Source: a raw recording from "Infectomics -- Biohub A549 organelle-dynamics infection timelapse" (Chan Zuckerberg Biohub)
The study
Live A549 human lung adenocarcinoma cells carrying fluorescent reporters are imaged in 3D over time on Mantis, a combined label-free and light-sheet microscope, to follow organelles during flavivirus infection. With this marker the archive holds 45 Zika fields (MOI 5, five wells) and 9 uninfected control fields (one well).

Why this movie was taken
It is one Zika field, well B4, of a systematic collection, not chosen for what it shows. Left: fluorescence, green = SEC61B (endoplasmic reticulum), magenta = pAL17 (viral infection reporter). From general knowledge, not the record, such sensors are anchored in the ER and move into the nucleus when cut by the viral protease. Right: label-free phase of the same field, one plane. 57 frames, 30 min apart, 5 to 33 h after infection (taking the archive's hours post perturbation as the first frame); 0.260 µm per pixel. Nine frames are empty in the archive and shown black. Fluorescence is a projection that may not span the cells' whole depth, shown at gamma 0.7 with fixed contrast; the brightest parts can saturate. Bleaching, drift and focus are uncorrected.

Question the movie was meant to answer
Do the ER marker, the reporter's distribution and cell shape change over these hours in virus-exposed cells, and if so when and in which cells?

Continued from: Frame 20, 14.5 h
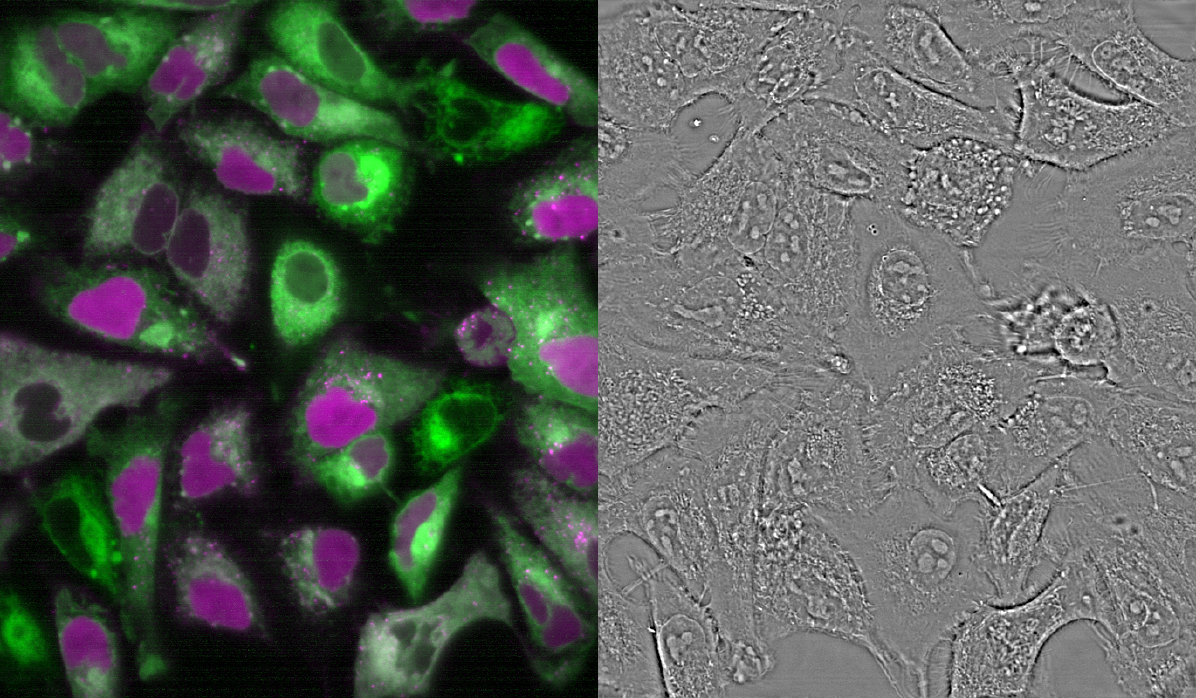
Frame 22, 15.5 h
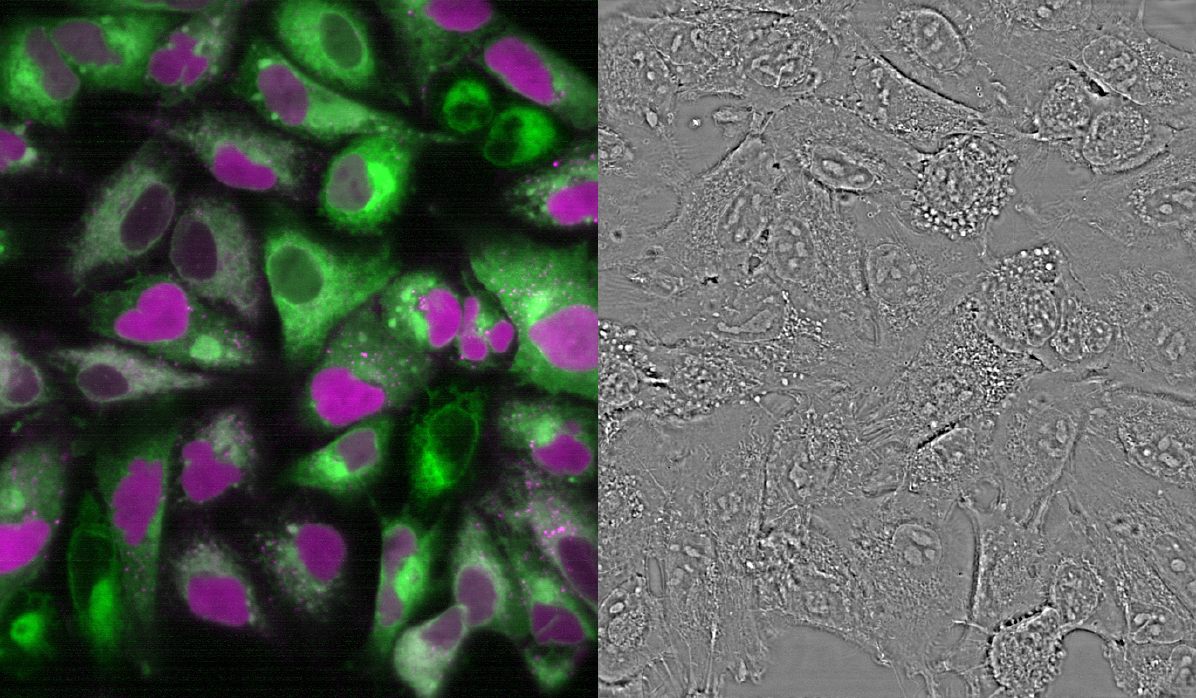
The cell with the clearest ER mass was in mitosis. By 15.0 h its small round body has become two daughters, and pAL17 already fills their nuclei. The left daughter regains a dense SEC61B mass with round bodies. The right one has several separate or deeply lobed pAL17-filled nuclear pieces, which probably formed as envelopes closed around missegregated chromosomes. Virus could contribute, but A549 is an aneuploid cancer line, so such errors need no infection. The fast nuclear return looks like re-import of reporter that had already been cleaved.

All three suspected mitoses also complete: each is two bodies by 15.0 h and a pair with reformed nuclei by 15.5 h. They make a natural comparison. The measured left-hand daughter returns pAL17 only to the baseline, under half the cytoplasmic level, as its mother had, so passing through mitosis does not by itself fill a nucleus with reporter. The upper-right pair's nuclei stay dark, consistent with little reporter.

The lower-centre daughters keep a thin, fading bridge, and one nucleus bends around a SEC61B clump, so such indentation can arise soon after division. The left-hand pAL17-rich cell notches its nucleus again beside a compact SEC61B mass, while its cytoplasm stays depleted of reporter.

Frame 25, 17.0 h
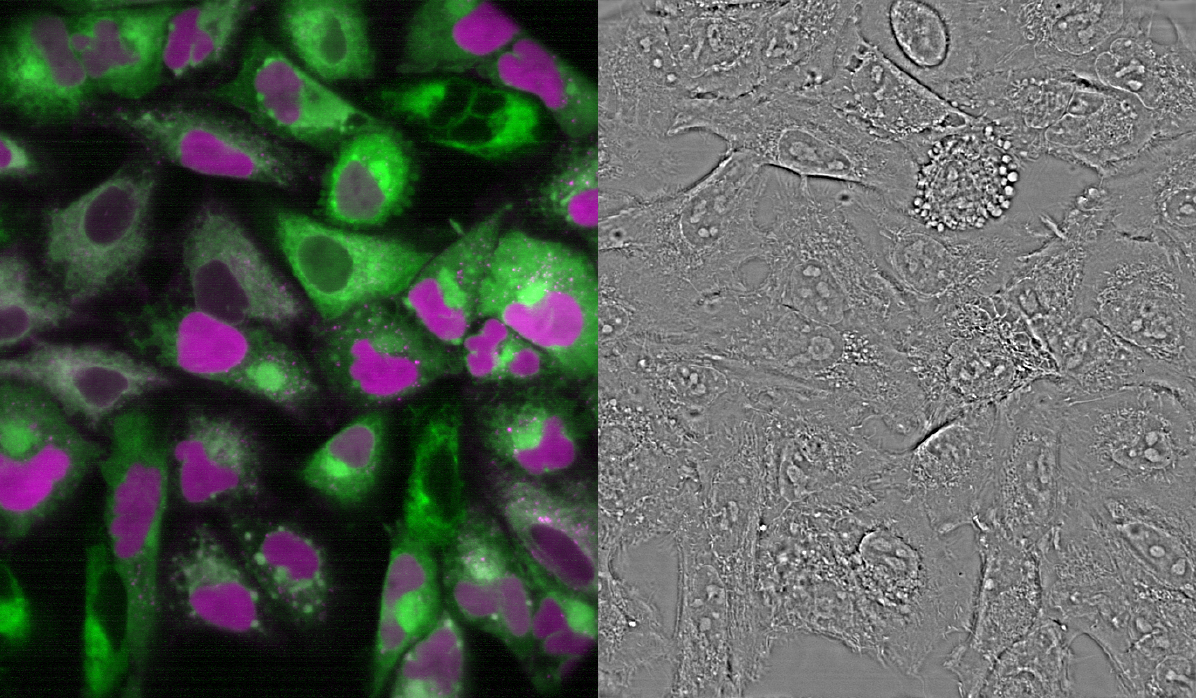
The population recovers from its recent divisions with no clear new mitotic entry, while its split by reporter position persists. Most nuclei now outshine their cytoplasm, about threefold in the left-hand cell and more than twofold even in the dim blebbing cell, whereas three neighbours toward the left keep pAL17 in a diffuse ER at the uninfected level. Asynchronous infection fits this better than any change shared by all cells.

The pair from the cell with the clearest ER mass spreads. Its left daughter keeps an indented nucleus beside gathered SEC61B, and its right daughter keeps separate-looking pAL17-filled nuclear pieces, supporting missegregation rather than a passing shape change.

The upper-right SEC61B-bright daughters flatten against each other. By 17.0 h they share one elongated outline with several dark nuclear compartments divided by thin SEC61B walls. Cytokinesis may have regressed, or overlapping daughters with lobed nuclei may hide their boundary.

The left-hand cell's nucleus rounds up while its compact SEC61B body persists apart from it, so its notching is reversible and the body does not require nuclear deformation. In the large right-edge cell, SEC61B condenses into a clump against an indented, pAL17-rich nucleus, although the cell has also moved further into view. The blebbing cell forms coarser blebs yet keeps its nucleus.

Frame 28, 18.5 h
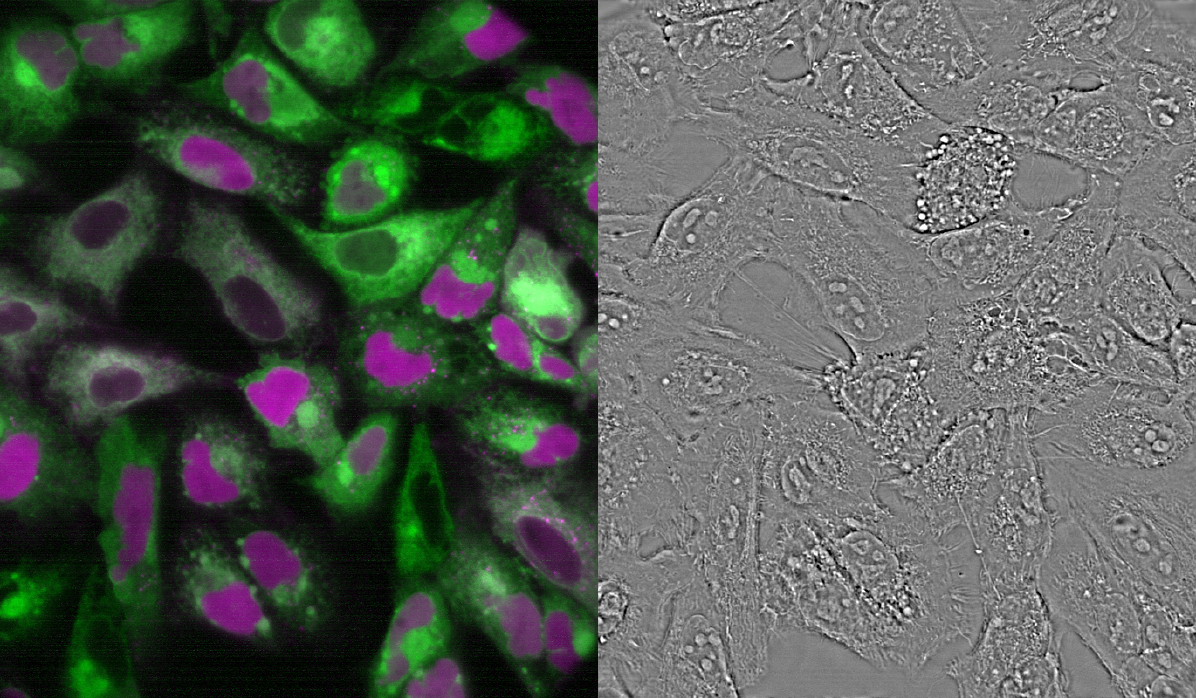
The large right-edge cell probably goes through mitosis or a transient loss of its nuclear envelope. Its nucleus holds pAL17 at 17.0 h. By 17.5 h the reporter has spread through the cytoplasm, leaving a ragged dark nuclear area crossed by SEC61B strands. The cell is compact by 18.0 h and by 18.5 h is re-spreading, with a small rimmed nucleus holding little pAL17. A sister may lie at the image edge, so division is not confirmed. Its SEC61B mass persists throughout, so this clustering can outlast loss of the nuclear barrier. The release also shows that its nuclear reporter was soluble.

The left-hand pAL17-rich cell contracts and shifts toward its right neighbour between 18.0 and 18.5 h, bringing its round SEC61B body against the nucleus. Its nucleus still holds about three times the cytoplasmic pAL17, so this looks like retraction so far, not envelope breakdown.

The missegregated daughter's nuclear pieces now appear as two smoother bodies, so some "separate" pieces were probably connected lobes. The upper-right SEC61B-walled compartments persist. Most measured nuclei outside the diffuse-ER cells stay pAL17-rich. Two measured cells toward the left still keep their reporter in a diffuse ER, so the population remains divided.

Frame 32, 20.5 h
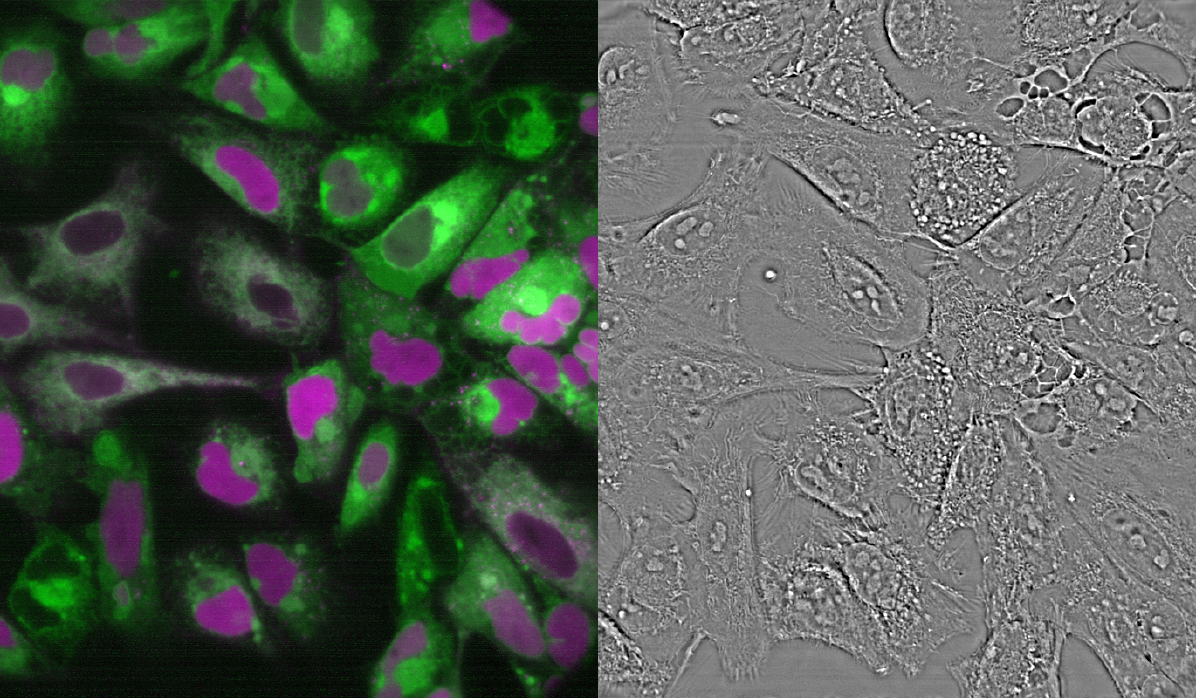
Several cells are now building large vacuoles, a second infection-like change beside the nuclear entry of pAL17. In the upper-right SEC61B-bright pair they appear in phase by 19.0 h, small and around the nuclear outlines, and enlarge through 20.5 h. More spread among the pAL17-rich cells right of centre by 20.0 h. Many match dark spaces outlined by SEC61B, so their membrane is probably swollen ER. Zika causes such ER-derived, paraptosis-like vacuolation in other human cells (PMC6971992), but overloading by SEC61B could also contribute. The larger SEC61B-walled compartments seen earlier in the upper-right pair had nuclear outlines in phase before any vacuole appeared, so they were probably lobed nuclei.

SEC61B also condenses beside the nucleus in the cell below the blebbing one, whose nuclear pAL17 is dim but has climbed from about half to nearly the cytoplasmic level, and in a strongly pAL17-rich cell farther down, where it indents the nucleus. ER gathering therefore accompanies nuclear entry in many cells, though brightness differs with expression.

The right-edge cell refills a multilobed nucleus with pAL17 from 19.0 h, as expected if already cleaved reporter is re-imported. The left-hand pAL17-rich cell keeps its nuclear pAL17, confirming retraction rather than division. Several diffuse-ER cells toward the left and lower right remain at or near baseline.

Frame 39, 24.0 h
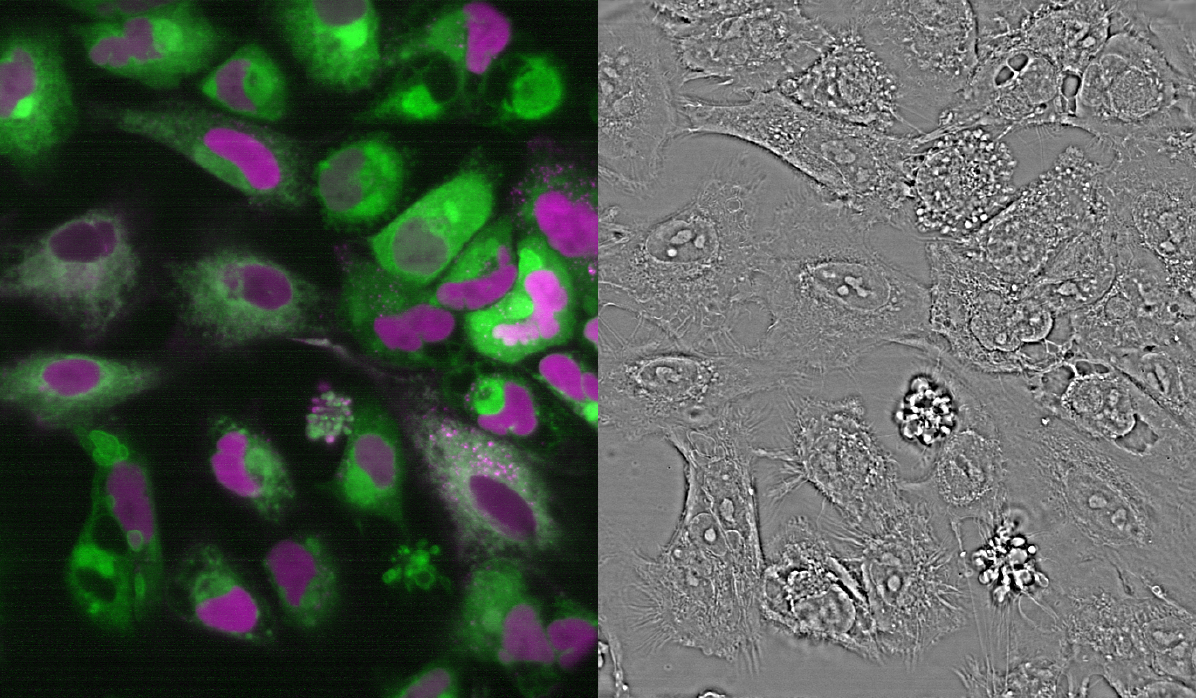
Two cells die with apoptosis-like morphology. One is the left-hand pAL17-rich cell that drifted to the centre, the first in which nuclear pAL17 overtook the cytoplasm. It contracts onto its nucleus and a rounded SEC61B body from 21.0 h, and by 23.0 h is a cluster of phase-dense blebs, about 15 h after that crossing. With a similar reporter, more than half of infected A549 cells died within 16 h of nuclear entry (PMC5850402), so virus is a likely cause. It sheds a pAL17-filled fragment at 23.5 h, and most of its pAL17 is gone by 24.0 h. The other, an elongated SEC61B-bright cell to its lower right, stays spread until 22.0 h and is blebs by 23.0 h. It expresses almost no pAL17, so the reporter cannot say whether it was infected.

A later group is now shifting. In two diffuse-ER cells toward the left, nuclear pAL17 climbs from about half the cytoplasmic level at 20 h to above it by 24.0 h; a third remains at baseline. The cell below the blebbing one has also crossed.

The upper-right cells' large vacuoles shrink, leaving a few at the border, while others persist right of centre, so vacuolation is partly reversible. The large cell beside the corpses gains many pAL17 puncta by 23.0 h, perhaps from lysosomal delivery or engulfed debris, without a matching nuclear rise.

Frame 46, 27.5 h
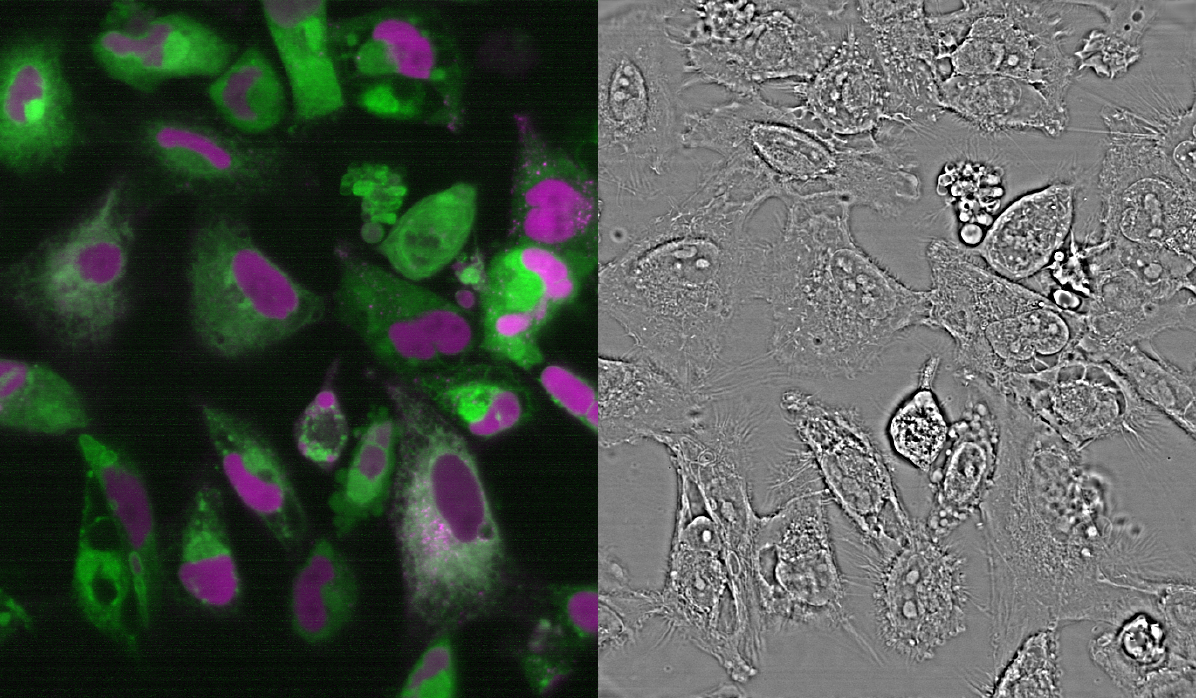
Cell death accelerates, and the three new deaths follow nuclear entry of pAL17. A lower-right cell with pAL17-filled nuclei becomes a cluster of phase-dense blebs by 25.0 h. The cell with the crescent-shaped, pAL17-rich nucleus right of centre breaks up between 26.0 and 26.5 h into SEC61B-rich fragments and round pAL17-filled bodies, probably pieces of its nucleus. The SEC61B-bright blebbing cell, followed since 7 h, keeps its nucleus until 26.5 h but is fragments by 27.0 h. Its pAL17 was always dim, yet its nucleus had outshone its cytoplasm since about 13 h, so its death also fits virus; SEC61B burden may add to it.

The oval SEC61B-bright cell beside it loses its nuclear pAL17 abruptly between 25.5 and 26.0 h while still spread, then rounds up by 27.5 h. Its nuclear barrier has probably failed, an early sign of dying or of interrupted mitosis.

The first central corpse's blebs coalesce by 25.0 h into a smooth, compact body with a pAL17-filled knob, and it does not re-spread. The other corpse's SEC61B fades and its debris disperses over the large neighbour, whose pAL17 puncta shrink to a juxtanuclear cluster.

Among survivors, one of the left-hand diffuse-ER cells now clearly holds more pAL17 in its nucleus and the last crosses by 26.5 h; the large neighbour does not.

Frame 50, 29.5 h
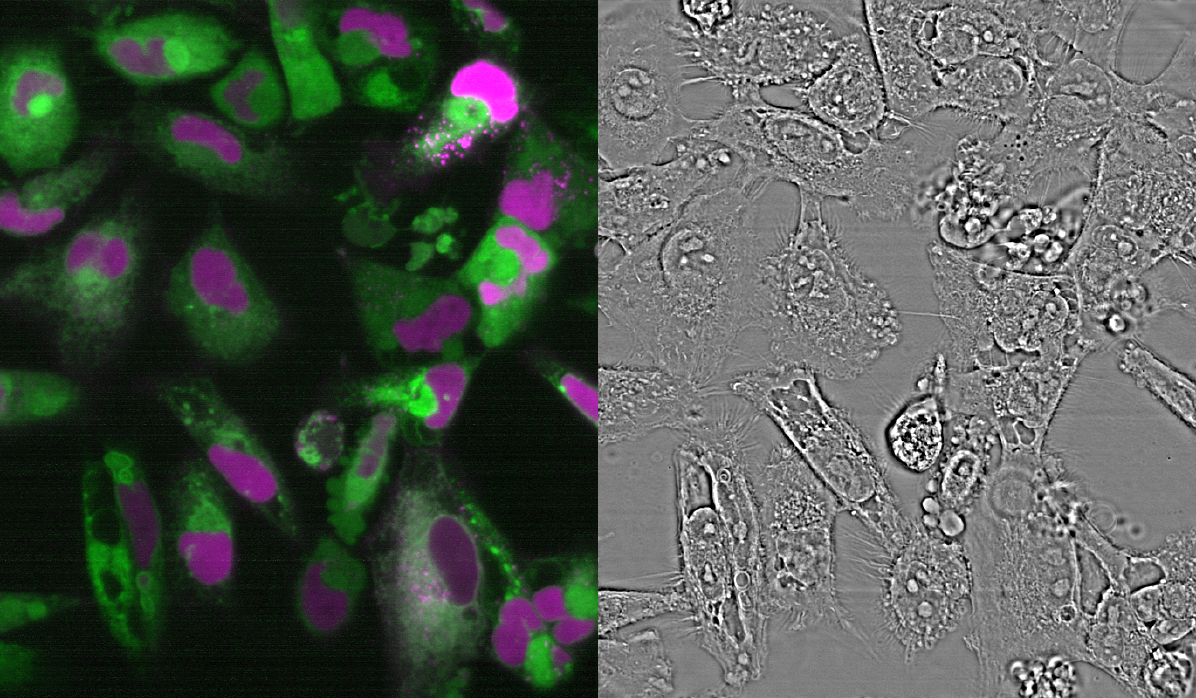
The oval SEC61B-bright cell right of centre dies, completing a sequence its dim reporter still records. Its nuclear pAL17 passed the cytoplasmic level by about 22 h and escaped near 26 h; the rounded cell stays intact through 29.0 h and is separate SEC61B-filled fragments by 29.5 h. Viral killing is therefore plausible even with little reporter. A cell at the bottom edge rounds by 29.0 h and becomes a cluster of blebs in phase, probably dying too. Beside the oval cell, the older corpse's pale SEC61B-containing bleb swells steadily, as expected in secondary necrosis, when a dead cell's membrane fails. The central compact corpse loses its pAL17-filled knob between 29.0 and 29.5 h.

The exceptionally pAL17-rich nucleus at upper right is not a switch-on: that cell migrates in from the edge from 28.0 h, as does the multinucleate or clustered group at lower right. In the elongated cell left of the compact body, vacuoles open at one end while nuclear pAL17 stays similar.

The late-shifting resident cells toward the left progress. One reaches about twice its cytoplasmic pAL17 and bends its nucleus beside gathered SEC61B; the broad one reaches four- to fivefold as its cytoplasm empties. The large spread cell at the bottom alone clearly keeps its pAL17 outside the nucleus.

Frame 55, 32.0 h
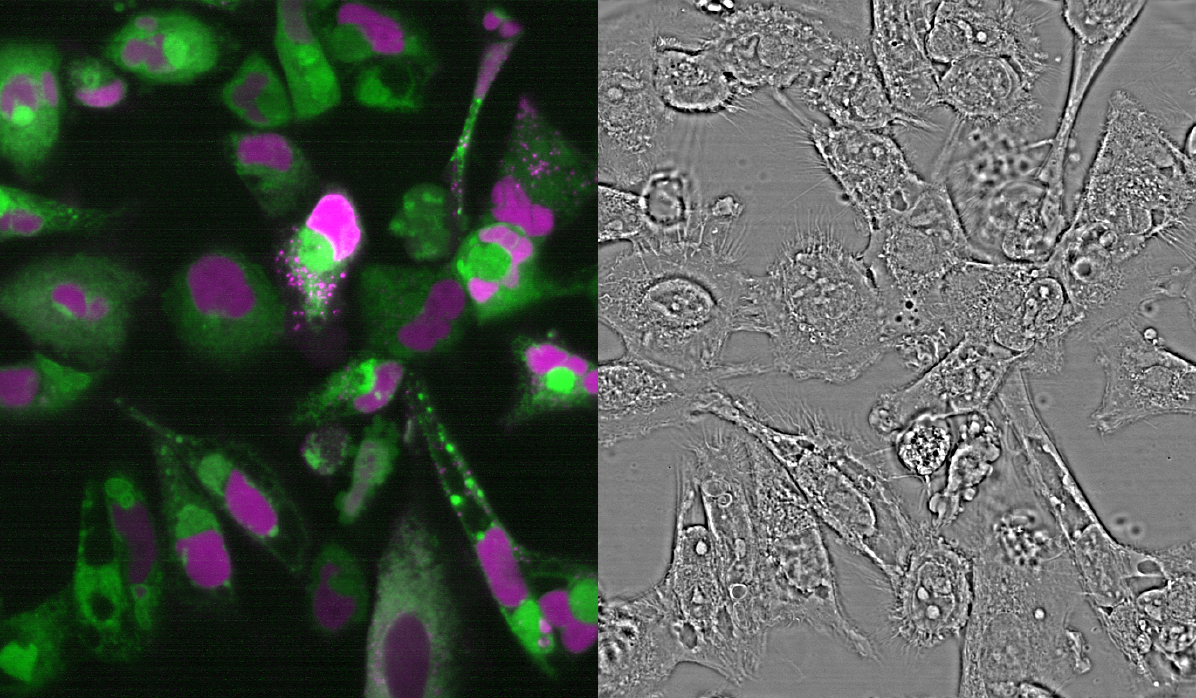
The cells remaining after the late deaths nearly all hold pAL17 in the nucleus beside gathered ER, and transient loss of nuclear compartmentation continues. In the right-edge cell, pAL17 leaves the nucleus for blebbing cytoplasm by 30.5 h and by 32.0 h refills lobed nuclear compartments around the SEC61B mass. Mitosis with faulty nuclear reformation or transient envelope rupture could do this; the image edge hides any sister.

The left-hand pAL17-rich cell that migrated in contracts abruptly by 31.5 h. Its nucleus retains pAL17, favouring retraction or early death over mitosis. The oval cell's fragments coalesce and swell into a fading body, probably secondary necrosis.

The late-shifting resident cells toward the left now hold several times more pAL17 in the nucleus than outside, mainly because the cytoplasm has emptied. The large spread cell at the bottom still has more outside.

In the elongated cell left of the compact body, vacuoles shrink as SEC61B gathers beside the nucleus, while nuclear pAL17 stays similar. The lower-right group was at least partly separate cells, since one extends away with a long, vacuolated process. The brightest pAL17 cell crawls inward, so intense nuclear reporter is compatible with active motility.

